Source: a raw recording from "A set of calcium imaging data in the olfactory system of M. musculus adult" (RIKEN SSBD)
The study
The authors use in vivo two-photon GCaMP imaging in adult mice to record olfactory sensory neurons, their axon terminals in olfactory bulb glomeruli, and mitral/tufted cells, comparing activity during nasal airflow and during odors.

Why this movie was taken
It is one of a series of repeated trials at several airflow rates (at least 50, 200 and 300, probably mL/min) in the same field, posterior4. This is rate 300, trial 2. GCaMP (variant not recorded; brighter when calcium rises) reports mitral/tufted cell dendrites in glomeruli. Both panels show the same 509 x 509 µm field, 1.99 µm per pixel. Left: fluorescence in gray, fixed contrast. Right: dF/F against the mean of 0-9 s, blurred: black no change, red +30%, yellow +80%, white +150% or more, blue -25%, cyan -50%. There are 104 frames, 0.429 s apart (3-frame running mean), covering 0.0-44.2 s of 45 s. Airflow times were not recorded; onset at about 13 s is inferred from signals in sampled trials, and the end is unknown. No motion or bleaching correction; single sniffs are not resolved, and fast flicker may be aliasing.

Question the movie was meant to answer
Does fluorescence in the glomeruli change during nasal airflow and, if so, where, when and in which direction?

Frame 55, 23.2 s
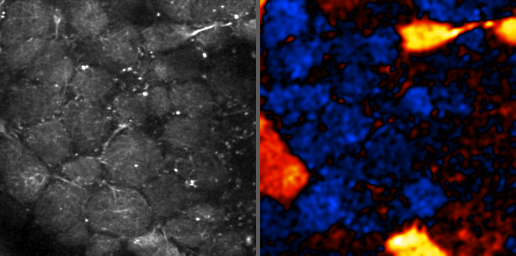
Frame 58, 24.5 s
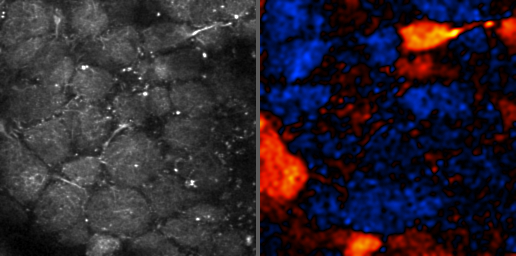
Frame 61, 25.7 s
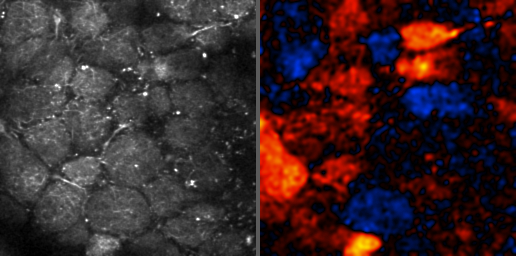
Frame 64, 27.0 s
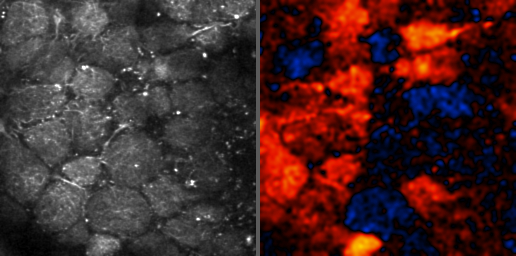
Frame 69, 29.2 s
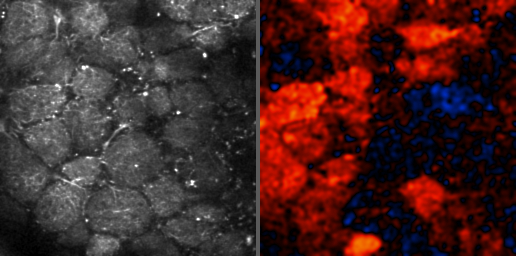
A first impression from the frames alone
Previously quiet glomeruli switch on as the leading responder collapses. Seen: between 23.2 and 24.5 s the leader falls from about 95% to 10%. The small lower-margin neighbor reaches about 45%, then 60-65%. The glomerulus beside the tapering one reaches 20-25%, then about 55% at 26.2 s. Neither showed a comparable onset response. These are opposite, near-synchronous changes in two distant parts of the field, so field-wide focus change is unlikely. Inference: they look like airflow off-responses. They could come from receptor neurons excited as pressure is released, from rebound after inhibition, or from the first unobstructed breath after flow. The rate 50 trial described in the notes argues against simple release from the adjacent leader.

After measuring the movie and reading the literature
Some smell-map units light up when airflow stops
In one field of one mouse's olfactory bulb, two small spots that barely respond when air starts flowing through the nose brightened by about 28-64% roughly 10 seconds later, when the airflow probably ended, in 6 of 6 trials examined, but the flow times were not recorded and the cause is unknown.

The central inference, that these are responses to the end of airflow, could not be tested directly: valve times, breathing and a second flow duration are all missing. What can be counted is this. In one field, two spots that hardly respond when air starts to flow brighten at a fixed time about 10-11 s later, in 6 of 6 trials (four at rate 300, one at 200, one at 50).

In the main trial the leading responder falls from 95% to 10% between frames 54 and 58 while its small neighbour climbs from 2% to 44% and then 61%, and a spot beside the tapering glomerulus climbs from 2% to 49%. The gray panel shows the same rises, image shift is at most 0.3 pixel, and the change reverses sign across a dark gap. The running mean and blur limit timing to about half a second but could not have made them.

The neighbour's half-rise lies between 24.0 and 24.25 s in all six trials. At rates 200-300 the leader falls at 23.7 s in 5 of 5, so one shared event, most simply valve closing, explains both. At rate 50 the leader was silent by 18 s, yet the neighbour waited until 24 s. That is a single trial, and the neighbour there is unsteady, with a second bump as large at 31-44 s. In that trial another adjacent glomerulus was active and fell during the same seconds, so release from some active neighbour remains possible; only the named leader is excluded.

Mechanism is open. For the fast phase (24-27 s), the rise does not follow how strongly a region was dimmed during flow (6 of 6 trials, split baselines), and the two spots are only mildly dimmed in most trials. That speaks against simple rebound, though a calcium floor weakens the test. For the slower overshoot after 27 s the relation does appear, in 6 of 6 trials (rho -0.23 to -0.59), as rebound would predict. Two processes may overlap: a quick, spot-specific rise and a slow, broader recovery. Sensory input returning or pressure-release excitation fits the first but is untested.

The nearest paper opened, PMC3578271, already reports OFF and rebound responses to odours in mouse glomerular neurons, with the duration test missing here. What remains is the stimulus (airflow) and the cell type (mitral/tufted dendrites). The probable source paper could not be read, and its Figure 1E may show this. I judge the observation repeatable within this field and a new case of a known kind.

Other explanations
(1) Release from the named leader alone. Against: 1 of 1 trial where the leader stopped early (rate 50). Under 10%. But release from any active neighbour is not excluded: at rate 50 the large glomerulus just above the neighbour (120,205) was active at 47% and fell to 20% through the same seconds. My first reading of this as extra evidence for flow end was too one-sided; it also offers another source of inhibition.

(2) Rebound after field-wide suppression. For: overshoot at 27-34 s and 34-43 s follows depth of suppression in 6 of 6 trials with separate baselines for the two terms (rho -0.50 to -0.59 at 300, -0.23 to -0.29 at 200 and 50). Rebound is reported for odours (PMC3578271). Against, for the fast phase at 24-27 s: rho -0.00 to 0.28 in 6 of 6; among 8 regions the least suppressed overshoot most in 2 of 6 trials (rho 0.76, 0.95), with rho 0.12-0.33 in the other 4. A calcium floor may hide depth of inhibition. The earlier off-step correlation (-0.69 to -0.81) is partly built in and is not used.

(3) First or resumed breaths. Neighbour half-rise varies by about 0.2 s, which neither supports nor excludes it. Untested; inside the sensory-input 50%.

(4) Fixed delay after onset. Untestable with one flow duration; 10-15%.

(5) Spontaneous fluctuation. Rejected at rates 200-300 (5 of 5); weakened case for the neighbour at rate 50, where a later bump equals the off-rise.

(6) Focus, drift, light spill: under 2%.

(7) Odour contaminant clearing: untested.

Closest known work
Nearest: PMC3578271 (opened). Two-photon imaging of mouse juxtaglomerular neurons with ON, OFF and INHIBITED odour responses; OFF latency tracked stimulus duration; 2% of 91 responding glomerular regions were OFF; 4 of 7 inhibited neurons rebounded. Same: rise at stimulus end, rebound. Left as new: airflow instead of odour, mitral/tufted dendrites, repeat at three flow rates. That paper has the duration test this dataset lacks.

PMC13116878 (opened): cites the probable source for airflow responses in about 50% of glomeruli (sensory axons) and 80% (mitral dendrites); no airflow off-response in the passages read.

PMC6397952 (keywords): mitral/tufted cells preferring odour decrements at constant flow.

PMC8059884 (keywords): mitral/tufted suppression nearly always accompanied by suppressed glutamate input, favouring a sensory origin of suppression.

PMC8691435 (keywords): honey bee glomeruli and clean air; no off-response in passages returned.

PMC3027679 (keywords): nasal flow rate in rat; no airflow off-response in passages returned.

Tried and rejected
Drift, focus and light spill: rejected. Trigger by the named leader: rejected by 1 of 1 informative trial; release from another active neighbour not rejected. Chance: rejected at rates 200-300; at rate 50 a later bump of the neighbour is as large. Rebound: first tile test shared a baseline; redone with split baselines, it fails for the fast phase and holds for the slow phase. Display processing: the blur (4 um) and 3-frame mean smear edges and timing but cannot create rises seen also in the gray panel, confined to structures; the 0-9 s baseline and unsubtracted offset affect amplitudes, not timing or sign; 16 x 16 px tiles mix glomeruli. Flow-duration and breath-locking tests: not possible with these files. Only one rate 50 and one rate 200 trial opened. One late search refused at the limit.

